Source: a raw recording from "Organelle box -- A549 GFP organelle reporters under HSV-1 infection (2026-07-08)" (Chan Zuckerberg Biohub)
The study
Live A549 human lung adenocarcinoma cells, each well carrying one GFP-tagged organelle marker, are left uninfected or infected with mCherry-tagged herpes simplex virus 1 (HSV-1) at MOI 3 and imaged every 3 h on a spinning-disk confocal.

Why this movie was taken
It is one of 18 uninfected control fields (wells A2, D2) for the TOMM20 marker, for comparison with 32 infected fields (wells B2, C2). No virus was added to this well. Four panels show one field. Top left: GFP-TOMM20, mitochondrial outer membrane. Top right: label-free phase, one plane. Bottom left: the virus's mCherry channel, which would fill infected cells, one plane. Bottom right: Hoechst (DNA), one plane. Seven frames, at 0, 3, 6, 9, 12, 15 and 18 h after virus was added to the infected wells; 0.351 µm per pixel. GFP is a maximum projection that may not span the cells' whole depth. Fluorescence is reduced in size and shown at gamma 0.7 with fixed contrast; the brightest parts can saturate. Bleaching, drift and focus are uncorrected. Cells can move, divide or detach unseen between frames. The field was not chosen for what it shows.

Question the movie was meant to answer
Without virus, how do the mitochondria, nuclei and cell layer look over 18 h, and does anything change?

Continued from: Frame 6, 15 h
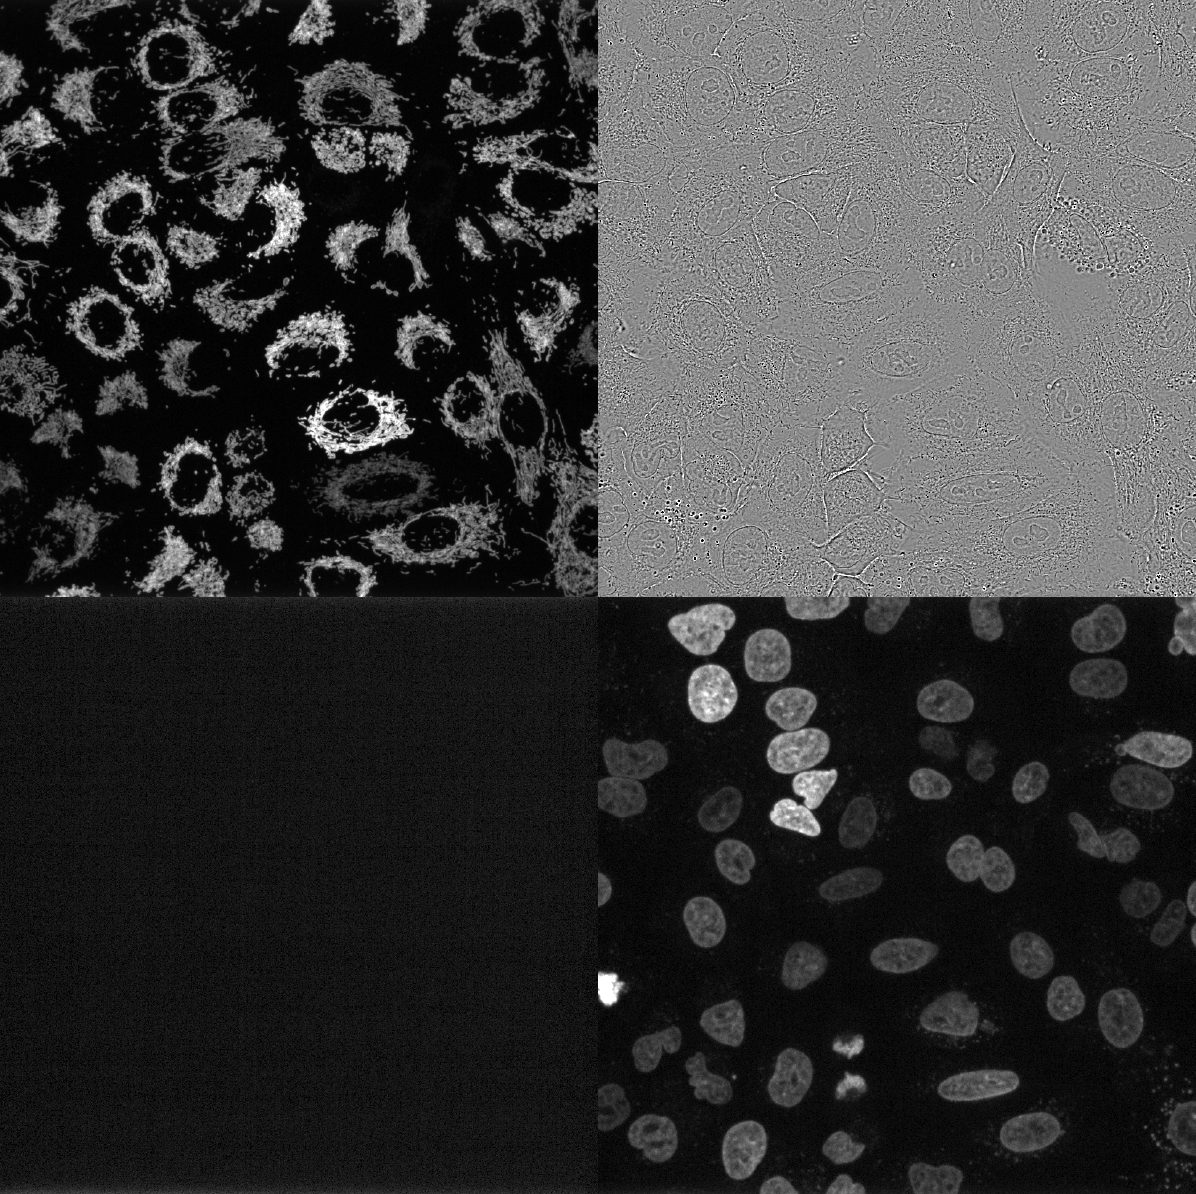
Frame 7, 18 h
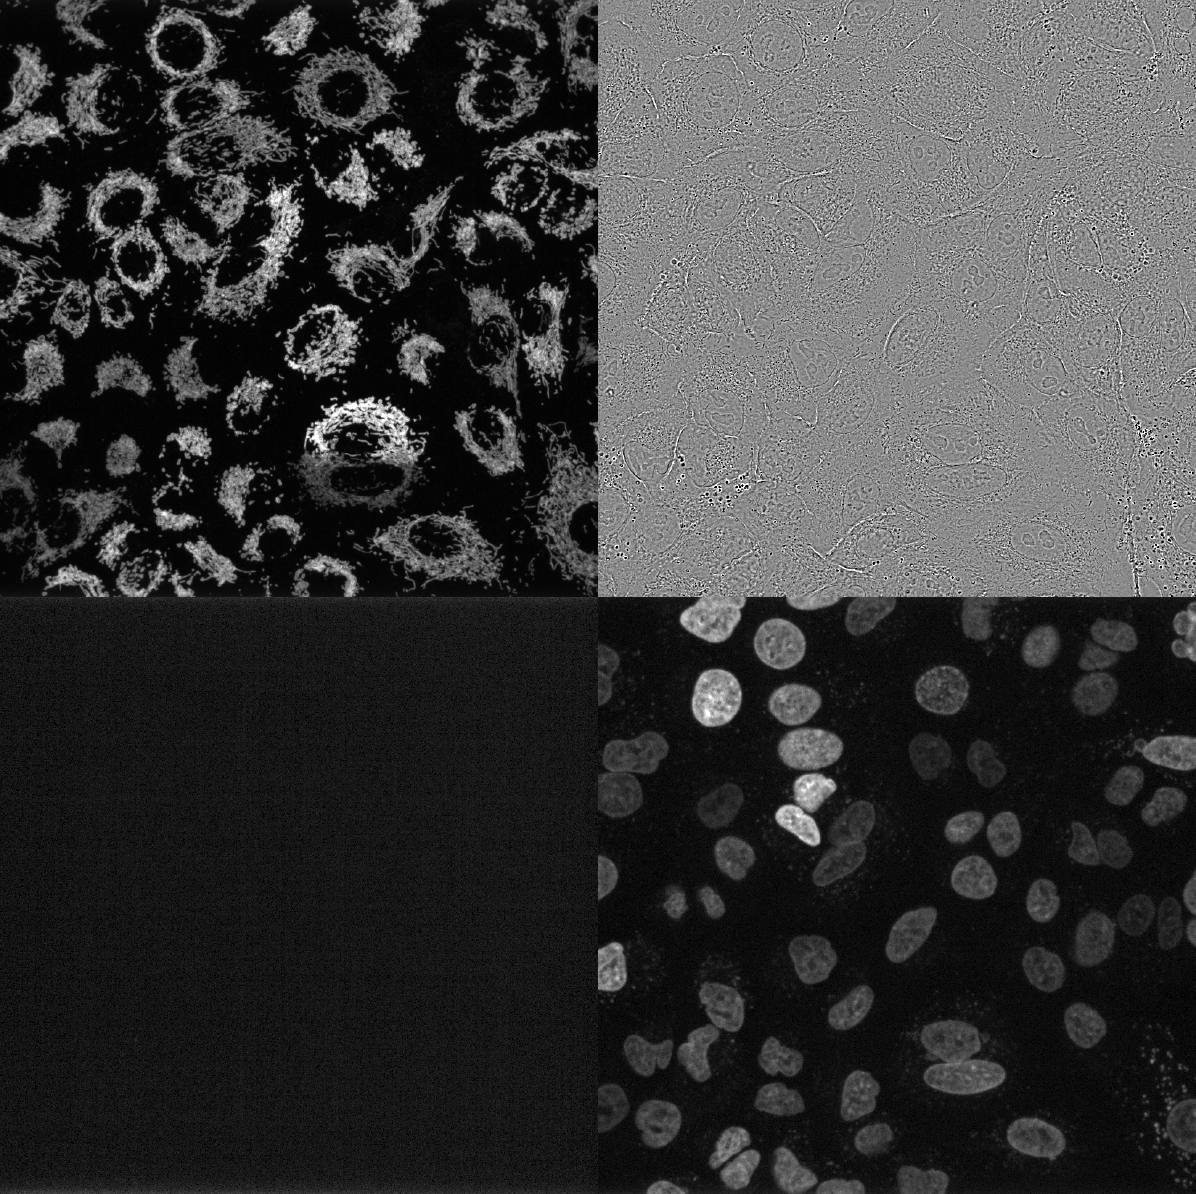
The uninfected layer keeps dividing at high density, with no sign of mitochondrial or nuclear collapse by 18 h. The 15 h dividing pair has probably separated into two cells with decondensed nuclei, and the condensed DNA at the left edge has become a nucleus beside regathered mitochondria, so that cell did leave mitosis. At least five more interphase cells appear to have divided unseen, at the left, at lower left and at upper right. The clearest is left of centre, where a ringed cell is now two, with small, dense nuclei and a mitochondrial ring each.

The stretched cell on the right has probably advanced about another 30 µm, into the strip that the sheet had already covered, its mitochondria still partly aligned. The layer remains continuous, with no bare substrate visible. The brightest cell now abuts its dim neighbour; their marker levels stay distinct, suggesting separate cytoplasms. Its mitochondria are again massed on one side of the nucleus, so the ring was transient.

mCherry stays empty. In this control, mitochondrial rearrangement mostly accompanies division, spreading and migration, an important baseline for judging infected cells.

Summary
A549 cells grow here as a patchy epithelial sheet that fills in by spreading, migrating and dividing, and their mitochondria are reorganised with each of these. At 0 h most cells hold short rods and threads around or beside an oval nucleus, while a few compact cells on the left pack mitochondria into balls. Those cells open out by 6 h. Mitoses are caught at 3, 9, 12 and 15 h. In mitosis, mitochondria scatter as short pieces (3 and 12 h). Daughters each inherit a share and regather it (6, 15 and 18 h), probably by transport along microtubules. In a cell stretching toward the gap, mitochondria align as long threads (9 h), then ring the nucleus (12 h). Bare substrate falls from about 27% of the field at 0 h to 5% at 9 h and 1% at 12 h, and none is visible from 15 h. Visible nuclei roughly double, from about 34 to over 60; entry from outside the field may contribute. The brightest cell's nucleus becomes smoother.

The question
Without virus, the layer changes a great deal but shows no general mitochondrial or nuclear collapse. It becomes crowded and continuous, daughters add many small nuclei (median cross-section about 230 µm² at 6 h, 180 µm² at 18 h), and mitochondria shift among crescents, rings, aligned threads and mitotic fragments. A few nuclei are lobed at every time, so irregular shape alone is not evidence of infection. mCherry stays empty throughout. Two other control fields, one from each control well, also close their gaps and gain nuclei. In one infected field, by contrast, mCherry appears by 9 h, bare area grows and Hoechst signal shifts to the nuclear rim. The movie answers the question partly: three-hour gaps hide many divisions, these few fields cannot give the control range, and TOMM20 layout does not report mitochondrial function.

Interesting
1. About five strongly Hoechst-stained nuclei at upper left seem to persist from 0 to 18 h without dividing. Brightness alone probably does not mark arrest: two dimmer neighbours there also stay undivided, while the bright branched cell probably divided by 6 h and a bright left-edge cell entered mitosis. Local crowding, higher DNA content (three of the five nuclei are large by 18 h) or dye retention could each contribute. Confidence is low; frequent imaging, a DNA-content assay and an ABCG2 inhibitor would test this.

2. Small Hoechst spots outside nuclei rise from about 10 at 0 h to about 180 at 18 h, conspicuously around one nucleus at the lower right edge from 12 h. They rise in both other control fields too, and lie on TOMM20 signal no more often than chance. This gives no support to mitochondrial DNA and fits dye building up in lysosomes, though a single Hoechst plane against a GFP projection is a weak test, and nuclear fragments or mycoplasma remain possible. TFAM and LAMP1 staining plus mycoplasma PCR would separate these.

3. After one division (9 h), sisters massed mitochondria on the sides facing away from each other, and the 6 h pairs look similar. It is not a rule: by 15 h one daughter of the 12 h metaphase cell probably holds its mitochondria on the side facing its sister. Centrosome position may set this polarity, or touching nuclei may simply leave room only outside. Imaging centrosomes and microtubules through many divisions would test it.

